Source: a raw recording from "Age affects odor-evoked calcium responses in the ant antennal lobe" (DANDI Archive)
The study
The authors image the antennal lobe of living clonal raider ants (Ooceraea biroi) during odour delivery, asking whether odour coding differs between young, nurse-like ants (about two weeks old) and older, forager-like ants (about two months old). Five general odorants, two alarm pheromones and paraffin oil solvent were used.

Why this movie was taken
It is one trial of many, not selected for its content. A 60-day-old worker received 48% ethanol, a general odorant, triggered from 2.4 to 7.4 s. Two-photon GCaMP6s reports calcium in Orco-positive olfactory sensory axons in the glomeruli. Right antennal lobe; up is lateral, right anterior (the picture may be rotated or mirrored). Top row: mean of 4 planes 25-70 µm deep; bottom row: mean of 4 planes 85-130 µm deep. Left: fluorescence; right: dF/F against the first 3 volumes (dark grey none, brighter a rise, black a fall). 40 volumes, 1.21 s apart, 0 to 47.18 s; 0.385 µm per pixel. Only 8 of 33 planes are used, so some glomeruli are missed. Planes were aligned in x and y only: depth shifts can cause flicker or mottling, and bleaching slow dimming; neither is corrected.

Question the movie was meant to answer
Does calcium in the sensory axons change around ethanol delivery, and if so where, when and for how long?

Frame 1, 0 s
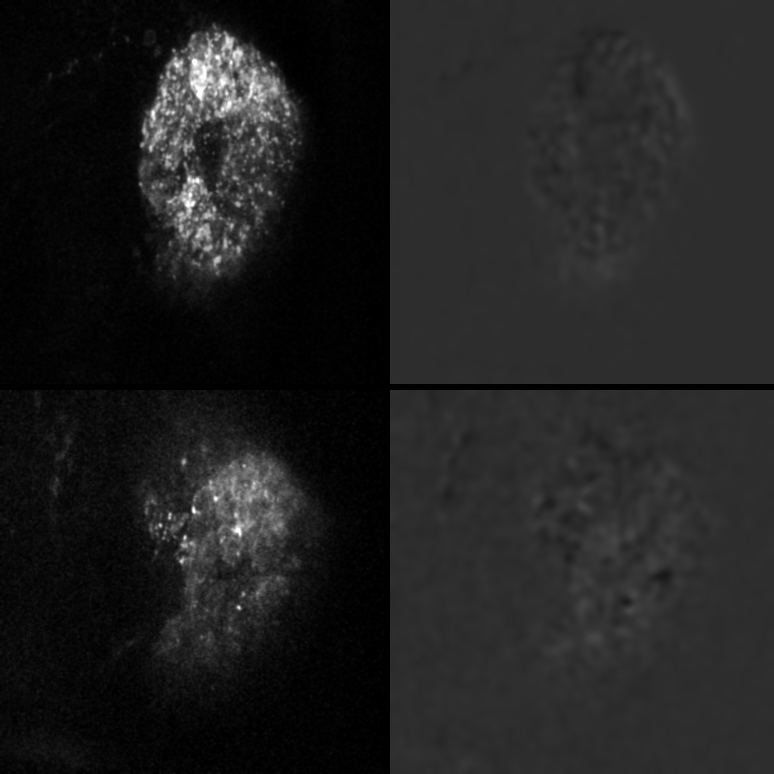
The sensory axons of the ant's antennal lobe are at rest, about 2.4 s before the ethanol trigger. Each olfactory neuron has its cell body in the antenna, where an odorant receptor paired with the co-receptor Orco forms an odour-gated cation channel. In insects generally, neurons sharing a receptor converge on one glomerulus; their spikes open calcium channels in the terminals, driving transmitter release onto projection neurons and local interneurons. Clonal raider ants have roughly 500 glomeruli, so an odour could be encoded by which few of them light up. GCaMP6s here reports only the presynaptic input, and its slow decay will outlast the underlying spiking.

Terminals fill the superficial lobe densely as bright puncta, probably axon branches and boutons, around a dim core that is probably poorly innervated by Orco axons. The deeper lobe looks dimmer and more diffuse, partly because tissue scatters light. This brightness reflects GCaMP amount and resting calcium, so it does not identify active glomeruli. The dF/F is nearly flat, with only fine mottling and a few small dark spots in the deeper lobe, and no glomerulus-sized rise. Because this volume belongs to its own baseline, that flatness is partly built in. The experiment now asks which glomeruli ethanol recruits, and for how long.

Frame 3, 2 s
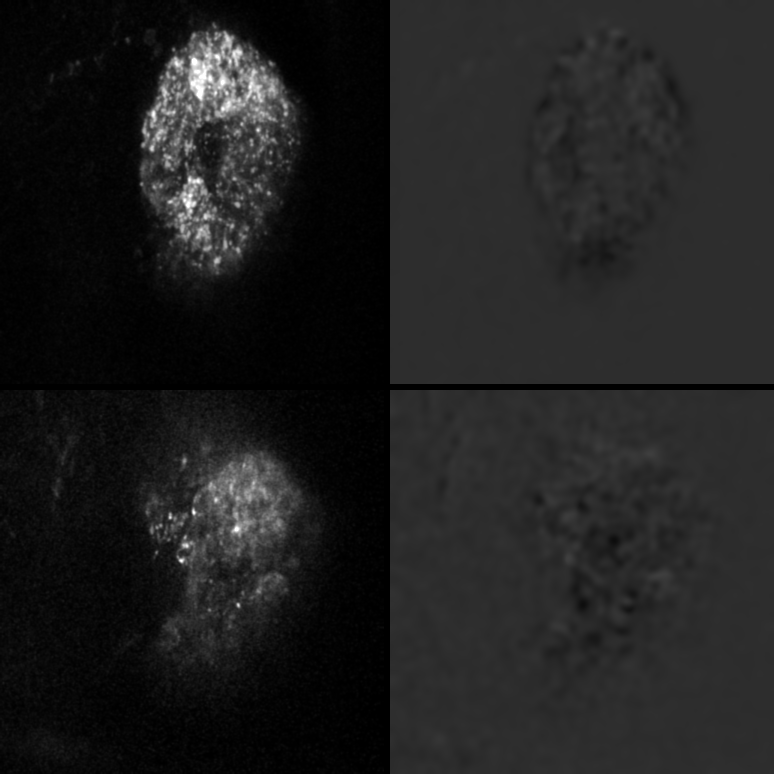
The sensory axons are still at rest as the ethanol valve is triggered: no glomerulus-sized calcium rise has appeared at either depth. In insects generally, olfactory neurons start firing within tens to hundreds of milliseconds of odour contact, but the vapour must first reach the antenna and GCaMP6s must then accumulate signal. This volume, which starts almost exactly at the trigger, is therefore probably too early to show a response.

The terminals show only faint mottling, slightly darker at the medial end of the superficial lobe and through the middle of the deeper lobe. Some of these places were slightly bright at 0 s, and one deep spot that was dark then is now faintly bright. That reversal fits a small depth shift bringing different axon branches into the planes better than odour-driven inhibition. It is also partly arithmetic, since these three volumes form the baseline and their deviations must cancel. They set the noise level a real response has to exceed.

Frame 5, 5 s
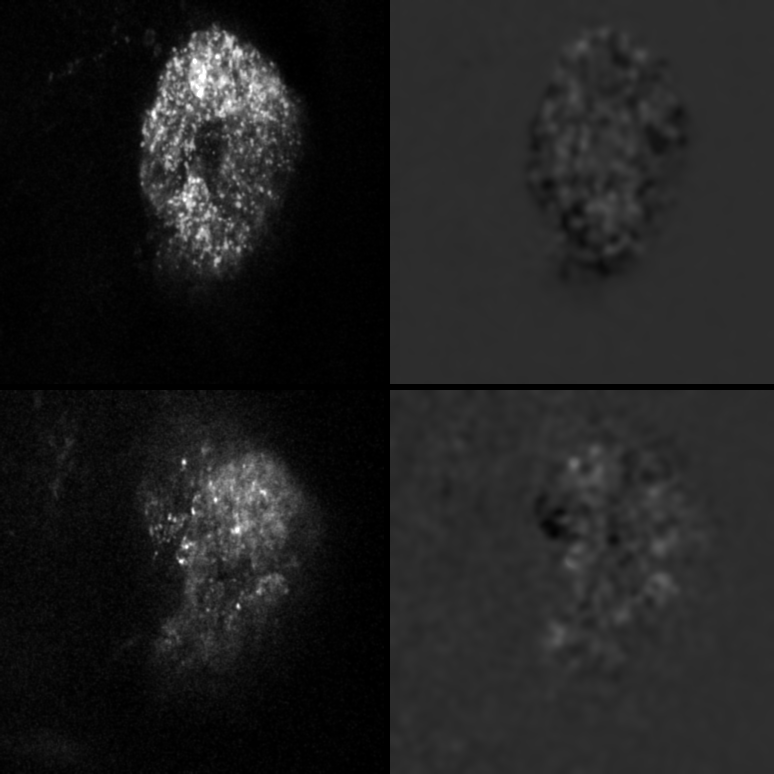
The sensory axons have had about 2.4 s of the ethanol trigger and still show no strong, clear glomerular calcium rise, only weak candidates. In the deep lobe, small patches brighten at the posterolateral, anteromedial and posteromedial sides, by about 10-20%, beginning in the preceding volume. The anteromedial one is rounded, sits over a compact cluster of terminals and could be a glomerulus beginning to respond. It was, however, already faintly bright at the trigger, which weakens that reading.

At the posterior edge, a cluster of bright axon puncta loses signal over the same two volumes, while two puncta just medial to it begin to brighten, by about 10%. The superficial terminals gain fine, intermingled rises and falls, mostly smaller than a glomerulus, with darkening at the medial end and anterior rim. Receptor neurons can be inhibited by odours, but these paired changes at both depths more probably reflect the brain shifting in depth. A real ethanol response should grow beyond this mottling and then fade after the trigger ends.

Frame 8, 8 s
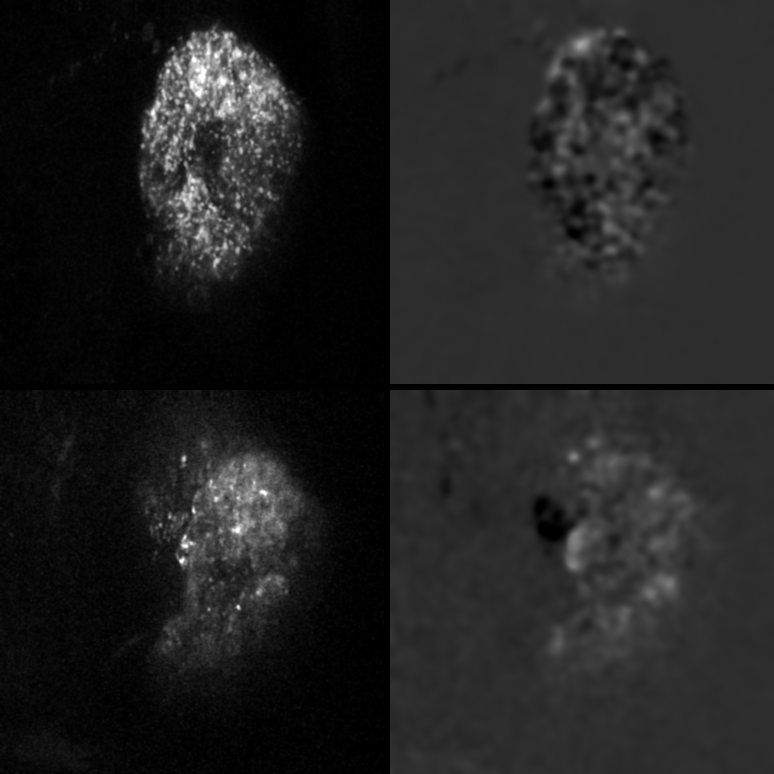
Ethanol still evokes no clear calcium response in the sensory axons, although two deep sites keep one possible. The anteromedial patch, about glomerulus-sized, reaches a little over 20% by 6 s and holds there to 8 s, about a second after the trigger ended, although its outline becomes more broken. The posteromedial spot peaks near 7 s and weakens by 8 s. A plateau followed by slow clearance would suit receptor neurons driven by odour; in another ant, Camponotus, glomerular responses can take several seconds to return to baseline [PMC2841603]. Both changes are, however, only slightly larger than the mottling.

The strongest sustained rise is a crescent at the deep posterior edge, which reaches about 30% and is still growing past the trigger's end. It could be a late-responding glomerulus. It lies over two bright axon puncta that brighten where they are, beside the cluster that keeps darkening, so either calcium or a local shift of tissue through the planes could produce it. Coarser superficial mottling, with a new bright patch at the lateral rim, points to tissue shifting. Sparse fibres posterior to the lobe also darken. A return to baseline at these sites would not by itself separate the two explanations.

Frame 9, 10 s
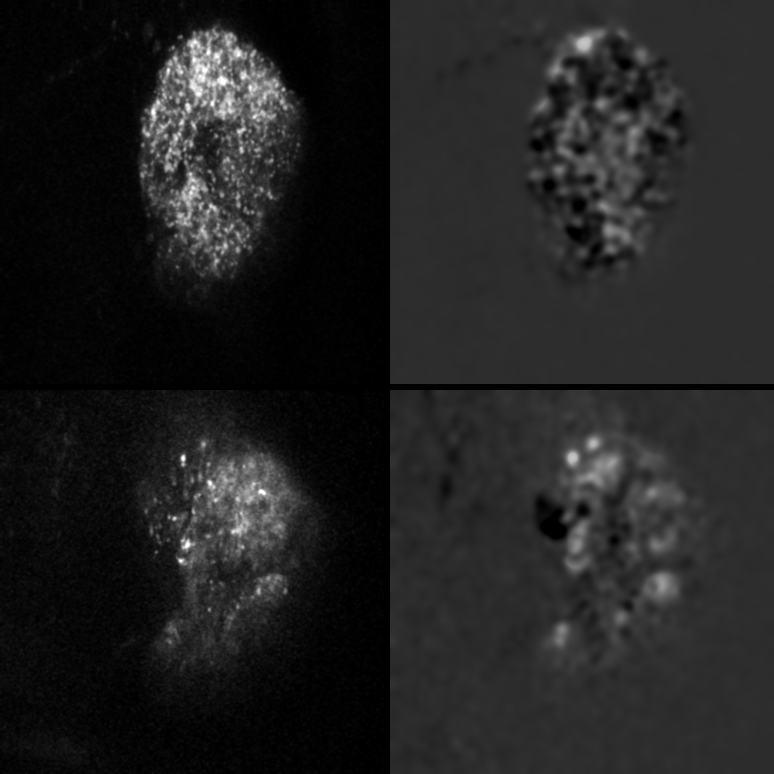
The deep sensory axons change more between 8 and 10 s than during the ethanol trigger, and tissue movement probably explains most of it. Two small round spots at the posterolateral edge brighten sharply, each over a compact bright punctum that stands out more in the raw fluorescence. The posterior crescent breaks into stacked arcs beside new dark spots without growing brighter overall, and the puncta along that edge are rearranged. Calcium can change how bright axons look but not which branches lie in the planes, so these paired changes fit a shift in depth.

The anteromedial patch, which had held steady since 6 s, steps up to a rounder, brighter, glomerulus-sized rise about 2.5 s after the trigger ended. Lingering vapour could drive late firing there, and a broader posterolateral patch also brightens. However, both rise together with the displaced structures, and the poorly innervated core of the superficial lobe narrows in the same volume, so neither is a secure ethanol response. Superficial terminals keep their mottling, with the lateral rim patch brighter still.

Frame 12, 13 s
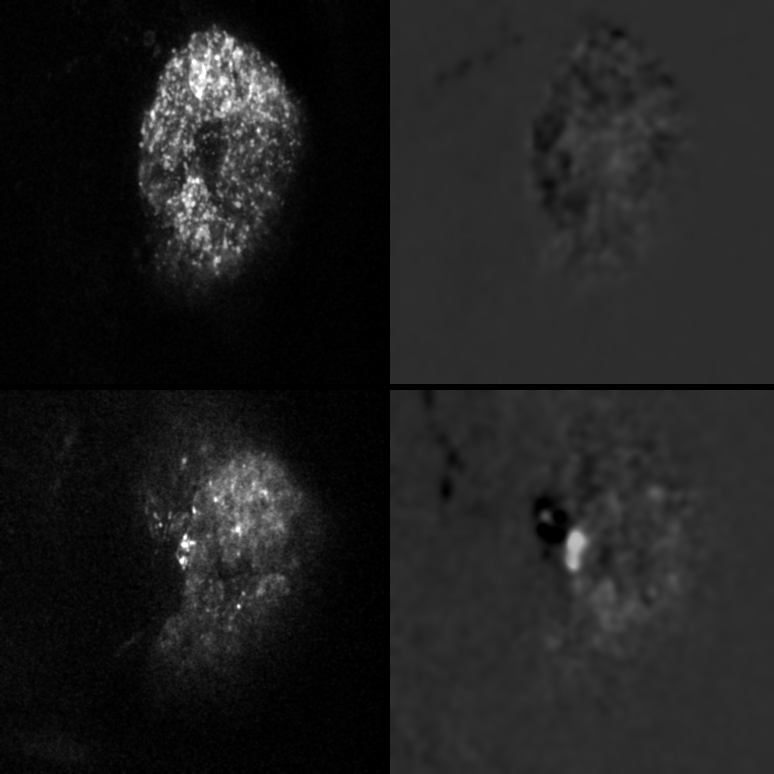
The antennal lobe appears to spring back toward its starting depth between 12 and 13 s, taking most of the apparent axon activity with it. Until 12 s the posterolateral spots and patch were still strengthening and the anteromedial patch stayed bright. Then, within one 1.2 s volume, these rises, many deep dark spots and nearly all the superficial mottling vanish together, while the bright puncta rearrange. GCaMP6s usually fades more gradually, and calcium clearance would not cancel rises and falls together at both depths. The anteromedial and posterolateral patches therefore were probably mostly displaced axon branches, though a small response hidden beneath is possible.

One deep posterior site does the opposite: it strengthens from about 40% to 60% as the lobe returns, becoming a compact bright spot over the same two intense axon puncta, beside a partly dark ring. Whole-lobe displacement does not explain it. The dark neighbour has barely changed since 8 s while this site has nearly doubled its rise, so it is not a simple exchange between the two either. Sustained calcium in those axons or a slower local shift remains possible. Medial deep terminals show a new, faint, diffuse rise, too weak to call an ethanol response about six seconds after the trigger ended.

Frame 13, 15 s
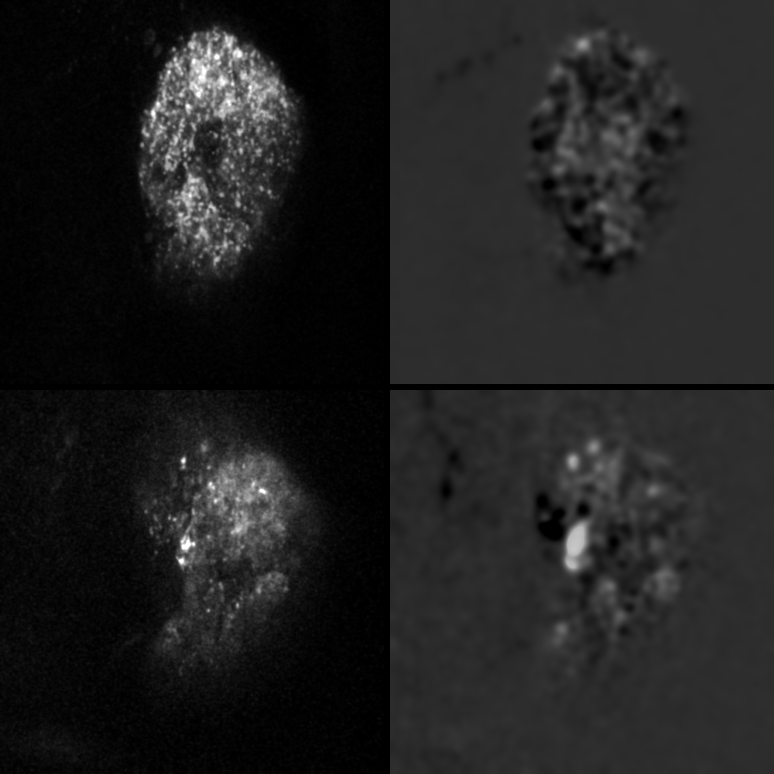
The antennal lobe appears to shift in depth again, restoring much of the pattern that vanished at 13 s. The two round posterolateral spots and the patch beside them return, as does the anteromedial glomerulus-sized patch, while dark spots reappear among the deep terminals and coarse mottling returns superficially. Bright puncta are rearranged in the raw fluorescence too. Ethanol ended more than seven seconds ago, and renewed firing would not be expected to restore matching rises and falls at both depths, so this recurrence strengthens the displacement reading. Muscle contraction or haemolymph pumping might move the brain this way, but neither is visible.

The posterior bright site has stayed on through both shifts and now strengthens to about 70%, lengthening laterally with a new dark spot at its tip. Its brightness therefore keeps climbing whichever way the lobe moves, although its outline still depends on position. Sustained calcium there cannot be excluded, nor can a slow local displacement. The sparse posterior fibres stay dark throughout, having lost over a third of their raw signal while the lobe itself has hardly dimmed, so bleaching alone is an unlikely cause; they have probably slipped out of the planes or lost calcium.

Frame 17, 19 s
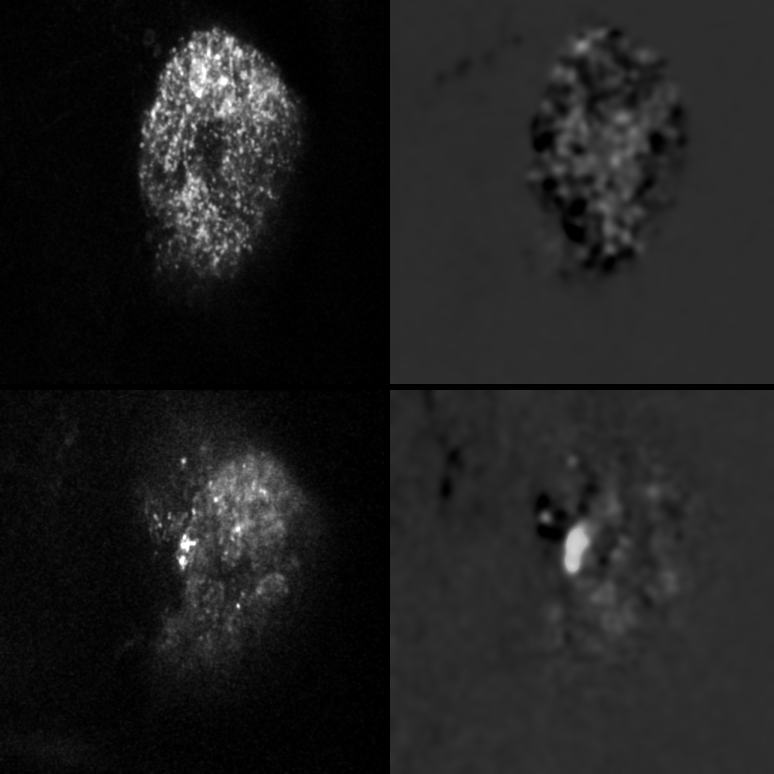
The deep part of the antennal lobe appears to hold its displaced position until 18 s, then snaps back toward the starting depth within one volume. The posterolateral spots and patch and the anteromedial glomerulus-sized patch stay almost unchanged for four volumes, then nearly vanish together at 19 s while deep bright puncta rearrange. The faint medial rise and dark ring seen at 13 s return, so they seem to belong to this position rather than to ethanol-driven firing. The superficial lobe does not follow: its mottling eases briefly at 17 s, when the deep lobe stays put, and is coarse again at 18 and 19 s. The brain may tilt or deform, or move partway through a volume so that the two depths catch different positions.

The posterior axon site now stays bright through three abrupt shifts and has climbed from about 70% to 100%. A whole-lobe shift explains this poorly, so sustained calcium in these axons deserves more weight, though slow local displacement beside the dark ring remains possible. Most of its rise followed the end of the ethanol trigger, and this single trial cannot tie it to the odour.

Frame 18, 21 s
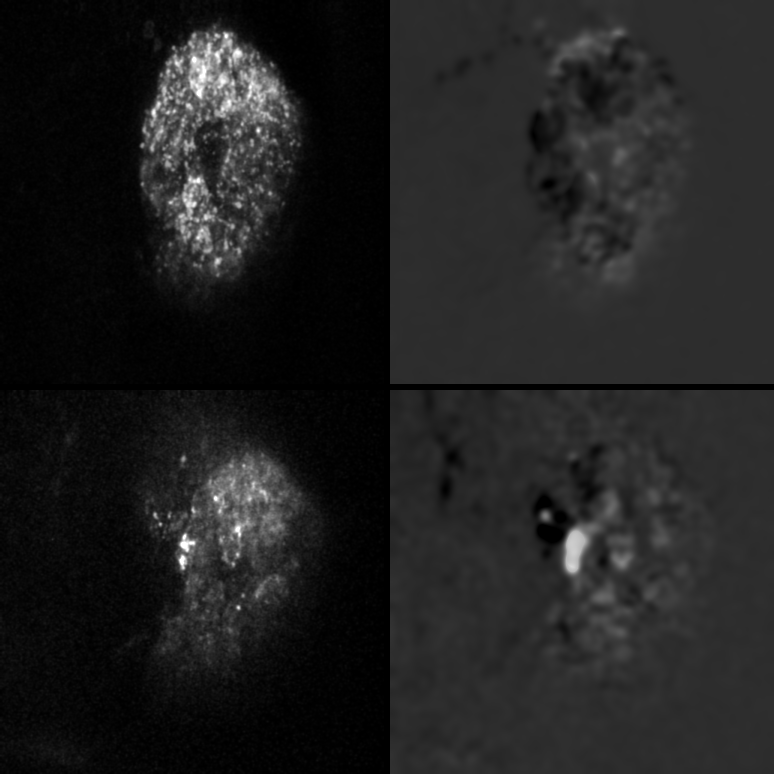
The superficial lobe now moves too, one volume after the deep lobe: its coarse mottling gives way to a smoother pattern. This favours a movement partway through the 19 s volume over a lasting tilt, provided the superficial planes were scanned first. Its poorly innervated core widens and sharpens again toward its starting size. The lobe does not return exactly to its starting depth, however: faint rises rim the lateral and medial ends, and broad, smooth falls cover parts of the posterior and lateral terminals. A new cross-section explains these mixed changes better than odour-driven firing 13 s after the ethanol trigger ended.

In the deep lobe, axon puncta now outline loops, and a new V-shaped rise lies along one. In honeybees, stained sensory terminals keep mainly to the outer region of each glomerulus [PMC4148592], so these loops are probably glomerular shells entering the planes.

The posterior axon site stays bright through this shift, slightly narrower, while the dark ring beside it enlarges. Sustained calcium and local displacement both remain possible.

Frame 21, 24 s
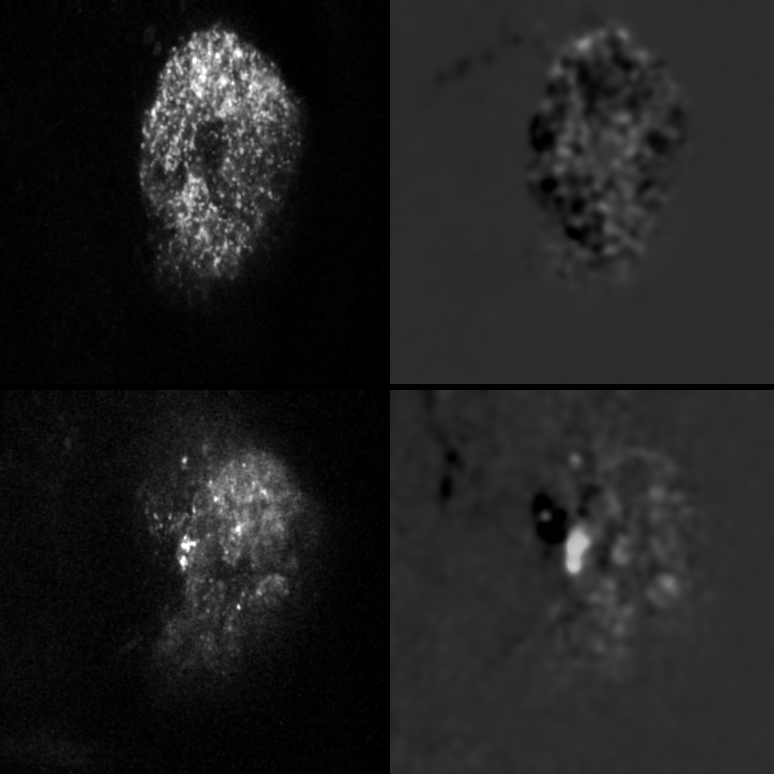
The antennal lobe appears to move partway back toward its displaced position, after staying fairly steady until 22 s. The superficial terminals carry most of the change: they keep their smooth pattern until 23 s, then switch to coarse mottling within one volume. The deep lobe moves much less. A small posterolateral axon spot is faintly back by 23 s, and the anteromedial, glomerulus-sized patch brightens over its cluster of terminals by 24 s, but both stay well below their height at 18 s. The two depths therefore do not move as one rigid block; the brain may tilt or deform, or move between the scanning of the two sets of planes.

The return is incomplete: the V-shaped rise becomes a rounder patch, and a faint arc traces the deep lobe's lateral rim, probably where its edge has shifted. The anteromedial rise again accompanies displaced structures, nearly 17 s after the ethanol trigger ended, so it still looks unlike an odour response.

The posterior axon site persists over the same two bright puncta, with its rise nearly steady at 84-88%, and its dark neighbour is almost unchanged. Neither follows this movement closely, so sustained calcium or a lasting local shift remains possible.

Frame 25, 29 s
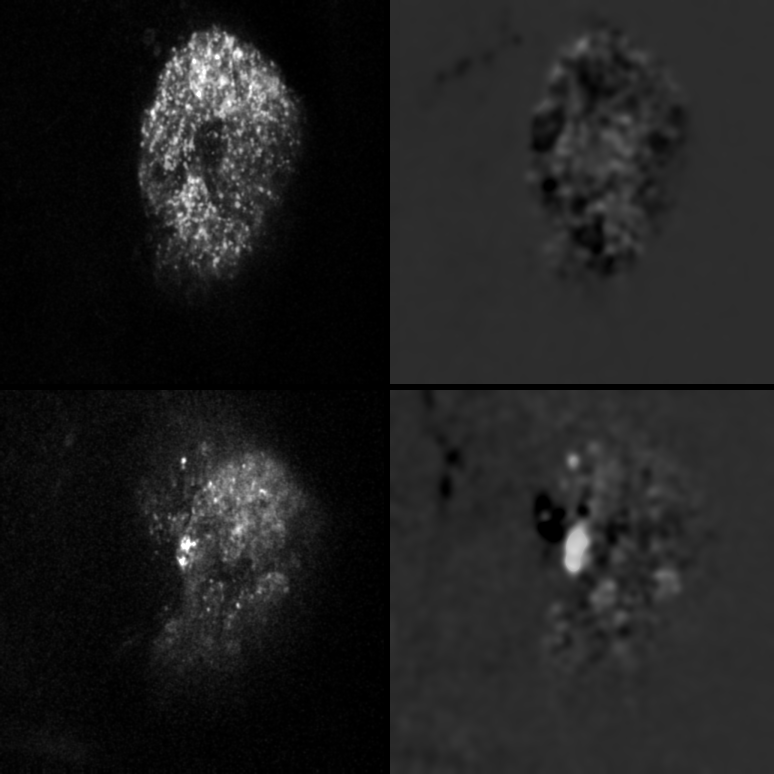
The antennal lobe relaxes toward its starting depth within one volume, at 25 s, then drifts back out more slowly through 29 s. At 25 s the superficial mottling collapses, the deep anteromedial patch and posterolateral spot nearly vanish, and a curved rise like the earlier V-shape sharpens over the central deep terminals. The superficial mottling then rebuilds in steps from 27 s. The posterolateral spot and anteromedial patch are clear again by 28 s, and more dark spots appear among the deep terminals by 29 s. This fast return and slower departure could reflect muscle contraction and relaxation, perhaps of the oesophagus that passes through the insect brain, but no muscle is visible.

A rounded medial patch, faintly raised since 13 s, stays through both positions at about 10-15%. More than 20 s after the ethanol trigger, it is too weak and late to call an odour response. The posterior axon site dips slightly at 25 s and then strengthens, from about 80% to 100% by 29 s, while its dark neighbour stays much the same. Its growth continues well after the odour and is not tied to either position, so whole-lobe movement alone does not explain it; sustained calcium or a lasting local displacement remains possible.

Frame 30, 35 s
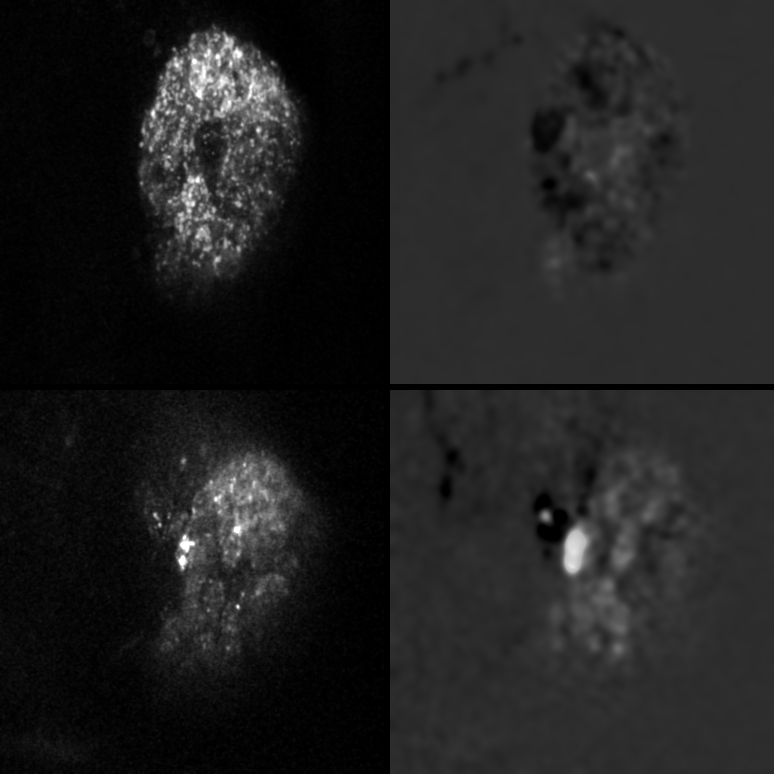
The antennal lobe makes two more brief returns toward its starting depth, at 31 and 35 s. Abrupt returns at about 13, 19, 25 and 31 s were spaced roughly 6 s apart, but this one follows after only 4 s. Such loosely rhythmic motion suggests muscle or haemolymph pumping, though neither is visible. At 31 s the superficial mottling collapses; the deep posterolateral spot has already weakened at 30 s, and the anteromedial patch weakens further. Superficial mottling is back within one volume, by 33 s, and the deep spot and patch strengthen through 34 s, so a slow departure is not a consistent feature. At 35 s the superficial mottling, spot and patch all fade.

Deep lateral terminals brighten diffusely at 34 s and stay partly raised through the 35 s shift, when medial terminals join them. A modest calcium rise is possible, but these axons also change cross-section, and the ethanol trigger ended over 26 s earlier.

The posterior axon site strengthens again, from about 100% to over 120% at 34 s, and loses little at 35 s. It has been brighter at each successive return since 25 s, so its slow growth is separate from the lobe's jumps. A small spot brightens inside its dark neighbour at 35 s, suggesting that position shapes the signal there.

